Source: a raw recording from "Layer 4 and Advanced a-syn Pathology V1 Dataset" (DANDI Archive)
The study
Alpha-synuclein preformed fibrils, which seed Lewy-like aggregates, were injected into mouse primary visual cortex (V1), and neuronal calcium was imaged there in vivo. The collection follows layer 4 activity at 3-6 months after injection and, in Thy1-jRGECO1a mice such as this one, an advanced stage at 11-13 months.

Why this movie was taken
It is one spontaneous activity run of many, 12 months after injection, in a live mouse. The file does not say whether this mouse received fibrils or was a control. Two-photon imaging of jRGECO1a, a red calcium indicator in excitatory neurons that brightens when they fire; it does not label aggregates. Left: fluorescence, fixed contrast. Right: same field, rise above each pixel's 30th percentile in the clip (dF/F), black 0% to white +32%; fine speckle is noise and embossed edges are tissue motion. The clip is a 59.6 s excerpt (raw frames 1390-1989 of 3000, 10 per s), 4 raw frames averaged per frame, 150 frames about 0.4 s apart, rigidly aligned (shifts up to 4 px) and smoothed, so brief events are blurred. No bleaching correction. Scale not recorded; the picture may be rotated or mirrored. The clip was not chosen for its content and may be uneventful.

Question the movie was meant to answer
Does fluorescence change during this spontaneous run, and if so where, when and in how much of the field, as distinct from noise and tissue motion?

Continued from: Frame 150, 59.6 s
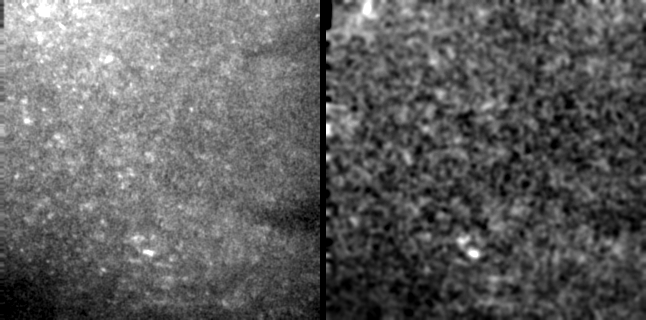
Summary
In visual cortex, spikes admit calcium, jRGECO1a binds it and brightens, and pumps then clear it. Without a stimulus, recurrent and thalamic input still drives firing. Here that activity looked sparse. Small structures, probably dendrites, small somata or processes, brightened singly or in loose groups at 3.2-4.0, 14.0, 34.8 and 58.4 s, and most faded in place within one to two seconds.

One compact structure in the lower field dominated. Only faint at 0.0 s, it brightened at 3.6-4.0 and 14.0 s, stayed raised over about 17.6-21.2 s and rose modestly several times between 23 and 29 s. From 31.6 to about 53 s it never returned to its early level, with its strongest signal at 44.4-44.8 s and a partial dip at 43.2-43.6 s. It fell over about 1.6 s, then resumed in short bursts and was bright at 59.6 s beside an active neighbour.

The neuropil haze rose across the field at 6.0 and 8.4 s (about 10-11% each), at 34.8 s (about 21%, the largest change) and at 59.6 s (about 11%). Clear dips below baseline came at 39.6-40.0 and 48.0-48.4 s (about 4-6%); smaller ones, of 2-3%, came at 9.2, 30.0 and 54.4 s.

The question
Partly answered. Fluorescence clearly changes at compact sites covering a very small part of the field, usually about two at once. The best evidence is the lower structure, near baseline at 0.0 s, strong at 14.0 and 34.0 s, and raised at 39.6 and 48.4 s while the whole field dipped. Upper sites at 14.0 s and the group at 34.8 s, decaying in place at different rates, are also convincing. Noise, by contrast, is fine speckle without persistence.

Changes over the whole field are also real as fluorescence, but their cause is unresolved. Brighter or dimmer illumination is unlikely to be the main one, because resting puncta did not change in proportion: at 34.8 s they gained about 4% in contrast while their surroundings gained about 19%. Movement clearly took part at 20.8, 32.4 and about 35 s, when puncta lost contrast or their layout shifted. Neuropil activity remains possible. The movie cannot address treatment or synuclein effects.

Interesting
1. One lower structure stayed raised for over twenty seconds. It could be an unusually excitable neuron or a dendrite with prolonged calcium entry. Slight tissue displacement coincided with parts of this (about 32-38 and 44-48 s) but had largely reversed at 40-42 and 49-53 s while the signal persisted, and the bursts at 4, 14 and 18-21 s came without it. I am confident of the elevation, less so of its cause. Its frequent activity also lifts its own baseline, so dF/F understates it. Test: follow it across runs at higher zoom, with targeted electrical recording, in fibril and control mice.

2. The lower structure was high when a second site beyond it brightened at 34.8-35.2, 38.8-39.2 and 45.2-45.6 s; the lower-field site active at 58.4 s was a different one. They could share input or be branches of one cell, but their correlation (0.33) nearly vanishes (0.04) once displacement and haze are accounted for, so confidence is very low. Test: correlate them over all 3000 frames against shuffled times, and trace them in a z-stack.

3. The whole field brightened by about a fifth at 34.8 s and was nearly back within 0.8 s. That could be a neuropil volley, brain movement, or both. Blood-related signals are a weak candidate alone: in V1, an activity-independent fluorophore changed by only about 1% on average at locomotion onset (PMC12119086). Confidence in the event is high, in its cause low. Test: record pupil, locomotion and a calcium-insensitive fluorophore together.

